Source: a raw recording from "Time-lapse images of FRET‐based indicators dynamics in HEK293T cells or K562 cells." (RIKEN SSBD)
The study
Clustered protocadherins are cell-surface adhesion proteins involved in neuronal self-recognition. Separately transfected live human HEK293T cells carrying a FRET donor or acceptor in the protocadherin ectodomain were mixed and imaged 24 h later on an Olympus FV1000 confocal. The collection compares original with optimized linkers, and matched with mismatched protocadherin pairs.

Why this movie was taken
It is one of several recordings of the matched mouse γB2-γB2 pair with original (pre-optimization) linkers, both proteins lacking the intracellular domain. Top, cyan: donor mTurquoise2 in EC1 (405 nm excitation). Bottom, yellow: acceptor Venus in EC5 of the other cell population, excited directly at 515 nm, so not a FRET channel. Both panels show the same 27.6 x 7.2 µm field at a cell-cell contact, one plane, 60x; 60 frames about 1.04 s apart, 0 to 61.2 s. Between frames 10 (9.3 s) and 11 (10.5 s) a 515 nm pulse was aimed at an undrawn 2.8 µm circle, centred 84% from the left and 77% from the top of each panel, to bleach Venus. Donor brightening there would indicate FRET. Lightly smoothed, enlarged 3x (0.046 µm per pixel); separate fixed contrast per channel; no drift or fading correction.

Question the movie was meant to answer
Does donor signal at the contact change when the acceptor is bleached, and if so where and by how much?

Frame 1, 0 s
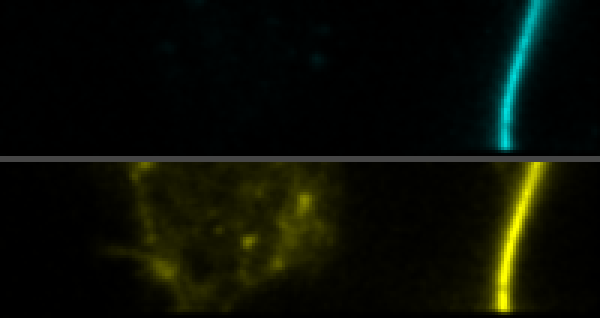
The two HEK293T cells are joined by an established contact where γB2 protocadherins have gathered from both sides. Each protein has six extracellular cadherin (EC) repeats. Structural work shows that matched clustered protocadherins bind across the gap head-to-tail through EC1-EC4, with EC1 of one facing EC4 of the other, while membrane-proximal domains support cis pairing and zipper-like assembly. That geometry should bring mTurquoise2 in EC1 close to Venus in EC5 of the opposing molecule. Both proteins lack the intracellular domain, so adhesion here does not depend on it; in other work, removing it often improves surface delivery.

Donor and Venus mark the same narrow, continuous, curved seam, far brighter than anything around it, as expected if trans binding traps proteins arriving from both cells. The opposing membranes are too close to resolve, so this overlap shows co-enrichment, not FRET. Several micrometres away, Venus also labels a patchy structure with puncta and a thin extension, probably internal and surface membranes of an acceptor-expressing cell; donor is barely detectable there.

This is the pre-bleach baseline. If Venus is quenching the donor, destroying Venus on the lower contact should brighten mTurquoise2 there, unless the original linkers place the fluorophores unfavourably.

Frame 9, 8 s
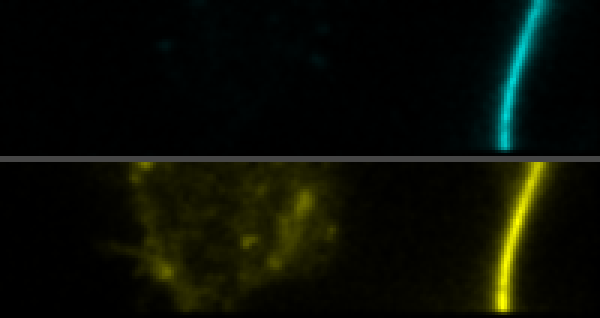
The contact holds steady through the baseline: the γB2-rich seam keeps its position, curve and continuity, with no gap or cluster forming. This fits a settled adhesive assembly, although a steady intensity cannot show whether individual molecules are exchanging within it.

Venus dims by about 5-6% along the seam and by a similar fraction over the patchy acceptor-cell structure. A loss shared by two separate places points to slow bleaching by repeated 515 nm imaging rather than protein leaving the junction. Donor along the whole contact stays level to within about 1%, so the coming pulse will be judged against a flat donor baseline.

Within the acceptor-expressing cell, most bright Venus puncta stay in place, but two small ones are mobile. One shifts by just under a micrometre in the first second and is then lost from view. Another, near the margin facing the contact, jumps about 1 µm outward between 6 and 7 s and then lingers there. Both are probably carrier vesicles, supporting the earlier reading that some of this Venus is internal.

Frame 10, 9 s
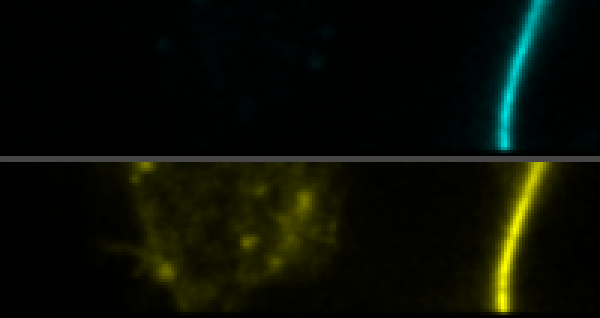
The γB2 contact did not visibly change in this last second before the pulse. The seam keeps its course and continuity, and neither mTurquoise2 nor Venus changes along it beyond frame-to-frame flicker. The trans-bound assembly is therefore stable on the scale of one frame, so an abrupt change confined to the target in the next frame would be hard to put down to the cells moving.

Venus is abundant in the lower contact, where the pulse will land, and donor is clearly present there too, so the test has both partners in place. The upper contact, outside the target, can serve as an internal control: fading from imaging or a focus shift should affect both stretches, whereas release from quenching should brighten donor mainly in the lower one.

In the acceptor-expressing cell, the main Venus puncta stay put. Fainter spots come and go, too weakly to distinguish vesicle movement through the plane from noise.

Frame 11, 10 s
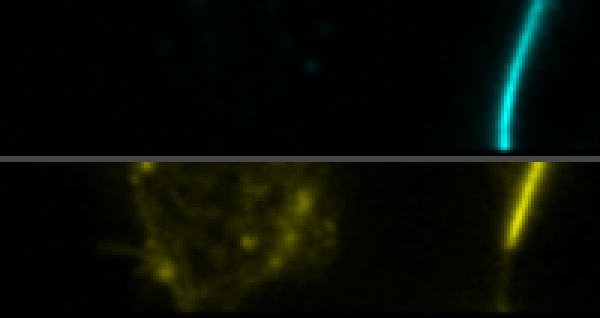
The 515 nm pulse destroys Venus within the lower contact, and mTurquoise2 there brightens while the contact itself stays intact. This is the expected sign that acceptors on one cell had been quenching donors on the other. About 12-15% of the Venus remains in the target, slightly more at its lower edge. The contact just above the target loses about 15%, while the far upper contact and the acceptor-expressing cell keep nearly all their signal. The proteins have not pulled apart, because the donor seam keeps its course and continuity.

Donor gains about 19% along the bleached stretch, about 3% where Venus was only grazed, and none measurable farther up. That graded match argues against a focus shift or cell movement and supports FRET between trans-bound γB2 even with the original linkers, at an apparent efficiency near 16%. The laser could still have contributed: bleached yellow proteins can become cyan-emitting, and CFP and Cerulean brighten 10-15% after yellow-excitation light without any acceptor [PMC3072413].

Venus climbs from bleached to intact over about 1 µm, with no moving front to judge mobility from yet.

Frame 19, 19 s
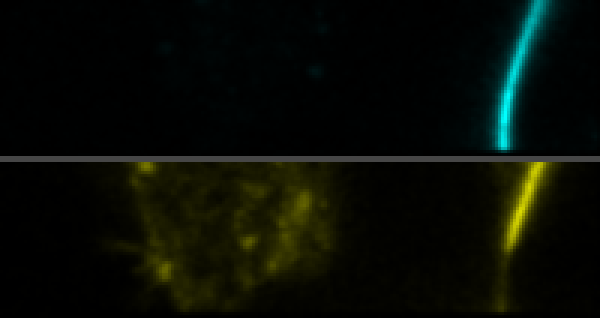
The bleached γB2 contact stays largely as the pulse left it. Venus remains depleted in the lower stretch and mTurquoise2 there keeps essentially its whole gain of about 19%, as expected if trans-bound donors still face acceptors that can no longer quench them. The persistence argues against a brief laser artefact but does not exclude a stable Venus photoproduct or lasting donor photoactivation.

Venus recovers only slightly over these 9 s, from about 12% to 17% of its earlier level after allowing for fading. The return is similar along the stretch rather than spreading from the edge, and the boundary with the intact contact softens by only about 0.1 µm. A freely diffusing membrane protein would usually mix much further, so most γB2 here is probably held by trans and cis binding. The small uniform return is easier to explain by Venus leaving a reversible dark state, or by exchange from above or below the plane, than by flow along the contact.

In the acceptor-expressing cell, the main puncta stay put while Venus fades slightly, consistent with continued imaging bleaching.

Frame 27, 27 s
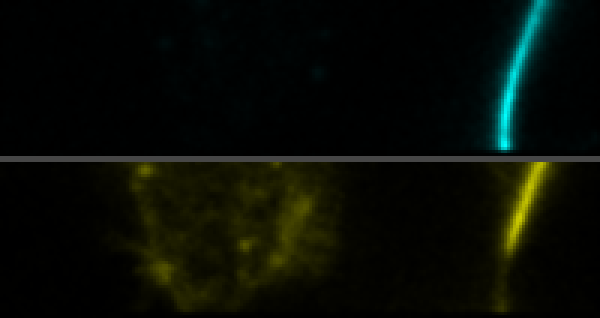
The bleached γB2 contact has settled into a slowly changing state: Venus shows no clear further return in the core of the lower stretch. The small early recovery therefore did not build into steady refilling, which is easier to explain by a small mobile fraction or Venus leaving a dark state than by general lateral flow. The edge of intact Venus creeps about 0.15 µm toward the lower end, but structures inside the acceptor-expressing cell creep the same way by a similar amount. The edge is thus probably being carried by the cells rather than advancing through the membrane, and most acceptor-bearing γB2 is still held, probably by trans and cis contacts.

mTurquoise2 remains about 18% above its earlier level along the Venus-depleted stretch. With few intact acceptors returning, little renewed quenching is expected, so this plateau fits lasting donor release.

In the acceptor-expressing cell, the bright spot in the patch facing the contact and the punctum on the opposite side both lose about a quarter of their contrast, beyond the general fading. Losses at two separate places suggest a small focus change or membrane movement. The thin extension on the side away from the contact is also dwindling.

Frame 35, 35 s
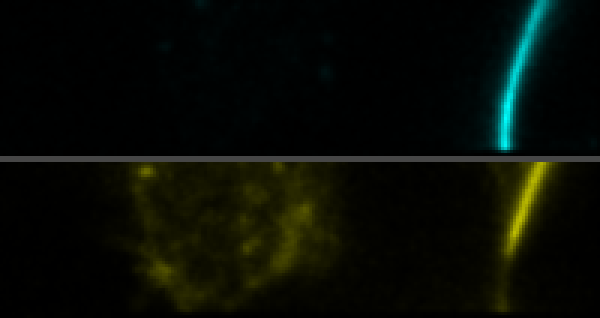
The γB2 contact holds its post-bleach state, which supports slow exchange of adhesive protein along it. About 25 s after the pulse, Venus in the core of the lower stretch is still only a faint trace. The edge of intact Venus has moved about 0.2 µm in all, matching a creep of the acceptor-cell structures, so relative to the cells it has hardly advanced, although it is becoming a little broader. Most acceptor-bearing γB2 is therefore effectively immobile on this timescale. Because both proteins lack the intracellular domain, its cytoplasmic anchoring cannot be what holds them, leaving trans and cis ectodomain binding as the likely restraint. The related γB4, similarly truncated, forms ordered arrays at HEK293 contacts [PMC11830823].

mTurquoise2 stays about 17-18% brighter along the Venus-depleted stretch, with little return of quenching. Venus in the upper contact dims slightly, as expected from repeated imaging, so a little donor release could also be accumulating there, too small to see.

Within the acceptor-expressing cell, the central punctum loses about a quarter of its contrast and becomes elongated, and the patch facing the contact also weakens. The first thin extension is nearly gone while a second, lower one has become distinct. Membrane moving through the plane would explain these changes together.

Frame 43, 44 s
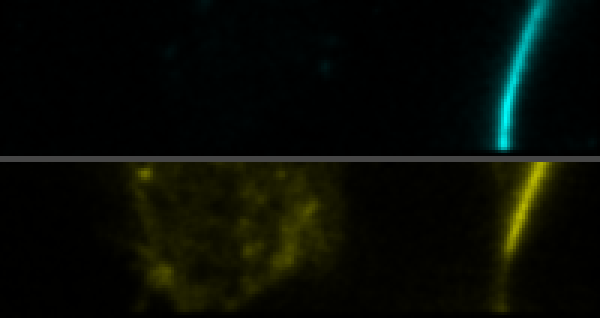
The γB2 contact still shows almost no exchange of Venus-bearing protein 34 s after the pulse. The edge between bleached and intact Venus has shifted about 0.25 µm, no more than the acceptor-cell structures have shifted in the same direction, and the core of the bleached stretch remains a faint trace. The slightly brighter Venus at its lower end probably marks the rim of the bleach circle. If so, intact acceptors border the gap on both sides without filling it, which strengthens the case for most γB2 being held in the adhesive assembly. Membrane proteins diffusing freely at about 0.1 µm²/s, a typical value from other work, would spread 2-3 µm in this time. Here the edge has only broadened by a small fraction of a micrometre.

mTurquoise2 stays about 17% brighter along the Venus-depleted stretch, as expected while few quenching acceptors return. Venus elsewhere dims only slightly.

In the acceptor-expressing cell, bright spots within the contact-facing patch come and go between successive frames, and its main spot, weakest near 38 s, begins to brighten again. That recovery points to movement through the plane rather than removal of protein. The central punctum stays dim and irregular, at little more than half its starting contrast relative to the cell.

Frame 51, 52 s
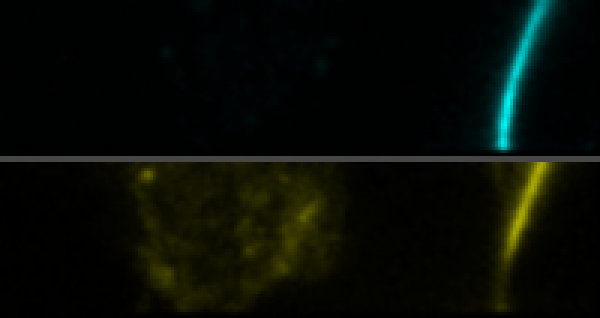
The γB2 contact is still in its post-bleach plateau 42 s after the pulse, so the adhesive assembly continues to exchange very little protein. Venus tapers visibly more gradually from the intact upper contact into the bleached stretch. The contact and the acceptor-cell structures have crept together by roughly 0.3 µm, which accounts for the edge's shift, but its broadening remains and fits a very slow leak of mobile γB2, at most about 0.003 µm²/s, or slight tilting of the membranes. Broad refilling is not seen. mTurquoise2 remains about 15% brighter along the depleted stretch, slightly less than just after the pulse.

In the acceptor-expressing cell, the spot in the contact-facing patch has brightened again, so its earlier dimming was not a lasting loss. The first thin extension has gone from view; the second, lower one is still present. A few very faint spots in the donor channel keep roughly the same places over this cell. Because the populations were transfected separately, these are probably violet-excited autofluorescence, such as lysosomes; uptake of donor protein from the partner cell is a less certain alternative.

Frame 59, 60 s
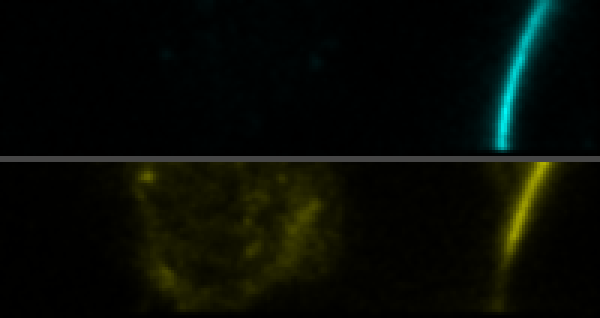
The γB2 contact ends the recording much as the pulse left it: 50 s after bleaching, its adhesive assembly has still not refilled the lower stretch with intact Venus. The seam itself has moved a little, its upper part bowing about 0.25 µm sideways and its lower part about 0.1 µm the other way, while acceptor-cell structures have crept about 0.4 µm along it. Relative to those structures the bleach edge has stayed where it was made and only widened. The brighter Venus at the lower end weakened over the last several seconds, probably because this creep carries a thin surviving rim out of the field, with imaging bleaching adding to the loss. Venus also weakens slightly in the acceptor-expressing cell, whose outline and main puncta persist.

mTurquoise2 remains brighter along the depleted stretch, so the matched proteins probably remain trans-bound while many donors stay unquenched, but the gain has slipped from about 19% to about 12%. The Venus that returned seems too little to explain all of this; donor bleaching or a small focus change could add to it. The movie's answer is therefore a modest, local, long-lasting but slowly shrinking donor gain, consistent with intercellular FRET despite the original linkers. A mismatched pair would test whether it depends on specific binding.

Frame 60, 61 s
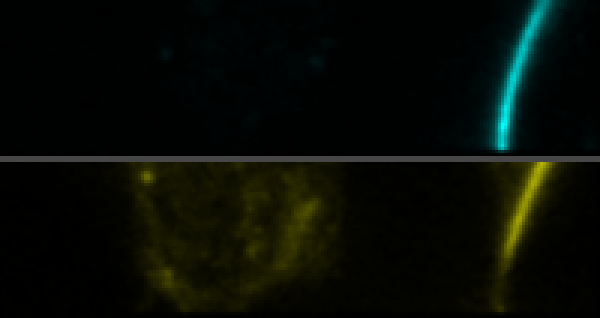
The γB2 contact did not visibly change in this last second, so the recording ends with the adhesive assembly intact and its bleached acceptors still largely unreplaced 51 s after the pulse. mTurquoise2 stays brightest along the Venus-depleted stretch, with only frame-to-frame flicker, and the edge of intact Venus has not advanced.

Venus at the lower end of the contact is slightly brighter than the stretch above it. One frame of this faint signal cannot show a recovery, but it leaves open that an intact acceptor pool still borders the gap on that side without filling it.

In the acceptor-expressing cell, the main Venus puncta hold their places. The faint donor-channel spots also recur in the same positions, so they are probably real structures rather than noise, though autofluorescence and a little donor protein remain indistinguishable here.

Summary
Two HEK293T cells adhere through γB2 protocadherins that bind head-to-tail across the gap, so donor and Venus gather in one narrow seam. The cytoplasmic domain is absent from both proteins, so neither adhesion nor accumulation here requires it. From 0 to 9.3 s donor was level while imaging slowly bleached Venus. The pulse then removed about 85% of Venus from the lower contact (10.5 s), and mTurquoise2 brightened there while the seam stayed continuous. The contact therefore survived as its acceptors lost the ability to quench.

Donor remained brighter there to 61.2 s, and most Venus did not return. From about 20 s structures in the acceptor-expressing cell crept roughly 0.4 µm toward the lower end of the contact, and the edge of intact Venus moved by about the same amount. Allowing for that, the edge stayed in place and only broadened, so most γB2 is effectively immobile, probably held by trans and cis contacts. In the acceptor-expressing cell, Venus faded gradually; several puncta persisted, one patch spot dimmed and returned, and the central punctum faded to about half its relative contrast.

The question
Yes: donor signal rises at the contact when Venus is bleached. The rise lies along the bleached lower 3 µm or so. It is about 19% at first, about 3% just above the target where Venus fell only about 15%, and nil farther up. It appears between 9.3 and 10.5 s, holds near 17-19% to 44 s, and slips to about 12% by the end. Taken wholly as FRET, 19% means an apparent efficiency near 16%; few donor pixels reach the display limit, so clipping barely affects it.

Local timing, the graded match to Venus loss and an intact seam favour intercellular FRET over drift or focus. Pulse effects are not excluded: CFP and Cerulean can brighten 10-15% after yellow-excitation light alone [PMC3072413], although mTurquoise2 was not tested there. Another original-linker recording gained about 16%, and two optimized-linker recordings about 41% for similar Venus loss. A fixed pulse artefact would not produce that difference but could supply part of the smaller gain. Dependence on matching is not tested here.

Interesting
1. The edge of intact Venus broadens very slowly, equivalent to about 0.002-0.003 µm²/s. This could mean a small mobile γB2 fraction or slow unbinding. Restricted exchange is fairly sure; its cause is not, since membrane tilt would also soften the edge. Longer FRAP with less imaging light, comparing free membrane and trans- or cis-binding mutants, would test it.

2. Faint donor-channel spots recur over the acceptor-expressing cell from the start, shifting slightly. They could be autofluorescent lysosomes or, less surely, donor protein taken up from its partner. Confidence in uptake is low. Imaging acceptor cells cultured alone, then co-cultures with lysosome markers and endocytosis blocked, would separate these.

3. A thin Venus-bearing extension on the side away from the contact is clear to about 20 s, then tilts and dwindles, and is gone by about 50 s. Meanwhile a second, lower one becomes distinct from about 30 s. They may be filopodia or retraction fibres. The exchange is fairly sure, retraction and growth unsure, because moving through the plane would look alike. Z-stacks with a stable membrane dye would decide.

